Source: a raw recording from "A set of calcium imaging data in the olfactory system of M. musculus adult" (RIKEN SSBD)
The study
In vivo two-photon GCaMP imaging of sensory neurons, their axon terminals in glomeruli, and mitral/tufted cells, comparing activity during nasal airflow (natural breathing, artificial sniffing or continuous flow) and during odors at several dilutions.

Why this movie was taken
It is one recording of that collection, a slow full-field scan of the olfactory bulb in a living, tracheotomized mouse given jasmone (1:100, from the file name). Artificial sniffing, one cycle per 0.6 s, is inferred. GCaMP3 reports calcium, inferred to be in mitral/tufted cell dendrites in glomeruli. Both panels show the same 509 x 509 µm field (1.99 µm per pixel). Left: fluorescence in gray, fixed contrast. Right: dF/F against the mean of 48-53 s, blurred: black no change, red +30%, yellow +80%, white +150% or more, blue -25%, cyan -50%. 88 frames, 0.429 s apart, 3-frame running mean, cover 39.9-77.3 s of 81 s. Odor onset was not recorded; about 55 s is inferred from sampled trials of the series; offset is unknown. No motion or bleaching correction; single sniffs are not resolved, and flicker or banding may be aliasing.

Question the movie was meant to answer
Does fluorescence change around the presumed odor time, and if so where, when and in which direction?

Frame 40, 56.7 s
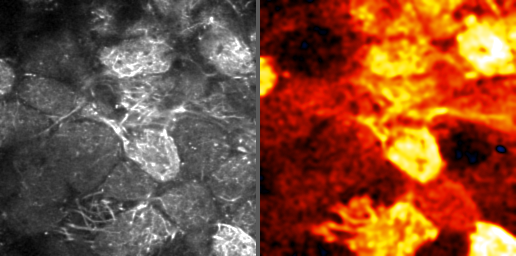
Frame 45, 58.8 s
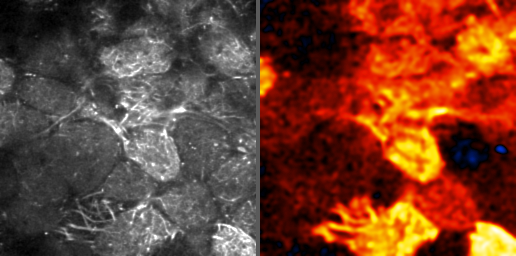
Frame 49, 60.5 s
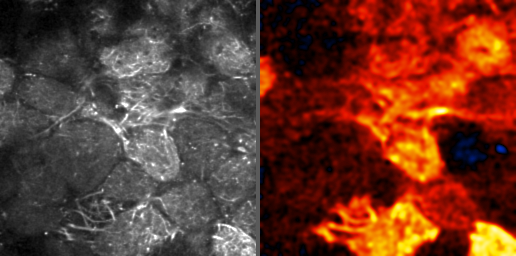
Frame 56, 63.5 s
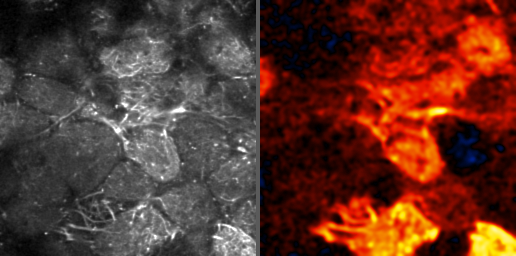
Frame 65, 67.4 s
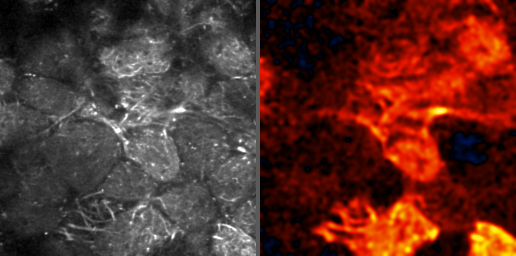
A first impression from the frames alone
One glomerulus builds late, peaks about 4 s after its neighbours and switches off last among the clear, rapidly clearing responders. Seen: the small round glomerulus keeps rising to about 60 s while the upper right and brightest glomeruli lose over 40% of their peak. At 67.8-68.7 s it holds near +30% as its surroundings clear, so it stands out as a sharply bounded disc, and it half-falls only at about 69.4 s. The notes report the same late order in three trials. Slow rise paired with slow fall suggests one slow process at both edges, such as odor accumulating and clearing slowly at its receptor, metabolism of jasmone in the mucosa into a second ligand, or facilitating glutamate release. Indicator kinetics alone should not differ this much between neighbours. The mechanism is inference.

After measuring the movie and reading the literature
One jasmone glomerulus turns on and off late
In one mouse's olfactory bulb, one of 12 measured regions that brighten to the odor jasmone, a small glomerulus (a cluster where smell signals meet), built up more slowly than the other 11 and stayed bright about a second longer than 10 of them, in all three trials; why is untested.

The mechanism cannot be tested here: there is no input imaging, odor measurement, other dilution or second animal. What follows is a timing result from one glomerulus in three trials of one mouse.

When jasmone arrives, most responding tissue in this field brightens at once, sags while the odor continues, and goes dark soon after 68 s. One small glomerulus does not. Among 12 measured regions it is the last to reach 90% of its peak in 3 of 3 trials: 57.5, 57.8 and 58.8 s, against 56.1-57.0 s for the rest. After the others have emptied it remains a bounded disc, half-falling at 69.3-69.6 s, while 10 of the other 11 half-fall by 68.7 s in every trial. The exception is the bottom glomerulus, which is slightly earlier in two trials, ties in the third, and has a longer tail. The claim therefore holds among responders that clear cleanly, as first worded. The stated 4 s peak delay is really about 1.3-5 s, because the top is flat. One bright neighbour lost only 27% by 60 s, not over 40%.

Could processing have made this? The movie is a 3-frame running mean of an excerpt, with smoothing. A simulated instant step through the same averaging reaches 90% at 56.5 s and half-falls at 67.9 s; adding a 0.4 s indicator lag gives 56.8 and 68.2 s. The disc lies outside both. Neighbouring haze works in the opposite direction: early brightness across the disc is nearly flat, so part of its early response may be borrowed light, and subtraction delays both edges. Drift and saturation are negligible.

Why it happens is open. A single slow lag switching off with the neighbours fits less well than one with a later switch-off, clearly in two trials and only weakly in trial 5. So a true delay at offset is favoured, but one shared slow process is neither shown nor excluded. Metabolism of jasmone remains possible, yet published metabolite delays are about 50-200 ms. Release from inhibition by fading neighbours is also possible; the small offset bumps are within the expected sniff-aliasing ripple.

The nearest paper opened, PMC8059884, already reports slow facilitating and prolonged glutamate input that differs between glomeruli for one odor, matched by calcium. PMC6397951 shows slow-rising glomeruli beside quickly clearing ones. What is left as new is a clean jasmone example with both edges late in the same glomerulus. The source paper was not found (a check carries no text). I judge this real, ordinary in kind, and of modest interest.

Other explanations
1. Jasmone metabolite from nasal mucosa (about 12%). For: delay at both edges and accumulation over inhalations is predicted. Against: published delays are about 50-200 ms for other odorants, not 1 s or more; untested here.

2. Slow odor build-up and clearing at its epithelial patch (about 12%). For: late at both edges. Against: simple receptor affinity alone gives opposite shifts, high affinity early on and late off, low affinity late on and early off (inference). Untested.

3. Lateral inhibition from adapting neighbours, relieved as they decay (about 12%). For: the disc grows while neighbours decay, and small bumps near offset (trial 5: 0.63 to 0.70 at 67.4 s; trial 4: 0.51 to 0.54 at 68.7 s). Against: bumps are the size of the expected sniff-aliasing ripple and differ in time between trials. Untested.

4. Haze, motion, saturation, row timing, display or running mean (under 4%). Against: checks. A simulated instant step through the same 3-frame mean reaches 90% at 56.5 s and half-falls at 67.9 s; a 0.4 s indicator lag gives 56.8 and 68.2 s. The disc is outside both. Row delay is at most about 0.1 s.

5. Local calcium buffering or saturation, or a different cell-type mix in this tuft: not separated, and part of the best explanation's local side.

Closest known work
Nearest: PMC8059884 (opened in passages). Same: glutamate onto mouse mitral/tufted dendrites shows slow "facilitating" rises and prolonged increases returning slowly after offset, differing between glomeruli for one odor, with correlated calcium in the same glomerulus; slowly increasing responses are recruited in weakly responding glomeruli at high concentration. Differs: other odors, and slow on plus late off are not paired in one glomerulus in the passages read. Left as new: only this jasmone example with both edges late in one glomerulus.

PMC6397951 (opened in passages). Same: wide-field GCaMP6f shows slow-rising glomeruli peaking long after offset, beside persistent and quickly clearing ones. Differs: mixed cell types.

PMC13684750 (opened in passages). Nasal metabolism delays glomerular responses by about 50-200 ms; other odorants.

PMC11908152 (opened in passages). Heterogeneous concentration dependence, not timing.

PMC3610170 (opened in passages). No matching late glomerulus in the passages.

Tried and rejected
Mixture of fast neighbours: a non-negative fit with six regions leaves structured residuals in 3 of 3 trials (-0.17 to -0.24 at 56.2-56.7 s, +0.10 to +0.19 at 68.7-69.1 s; baseline sd 0.01-0.02). Running mean or indicator lag: simulated, cannot make it. Undoing the 3-frame mean: adds noise and a ripple near 1.5 s, as expected for a 0.6 s sniff sampled every 0.429 s, so small bumps are not interpreted. Unequal rise and fall constants: not established after a check, which corrects a stronger statement in my first version. "Last off of all": rejected, since the bottom glomerulus ties in trial 5 and has a longer tail. Drift, duplicates, saturation: rejected.

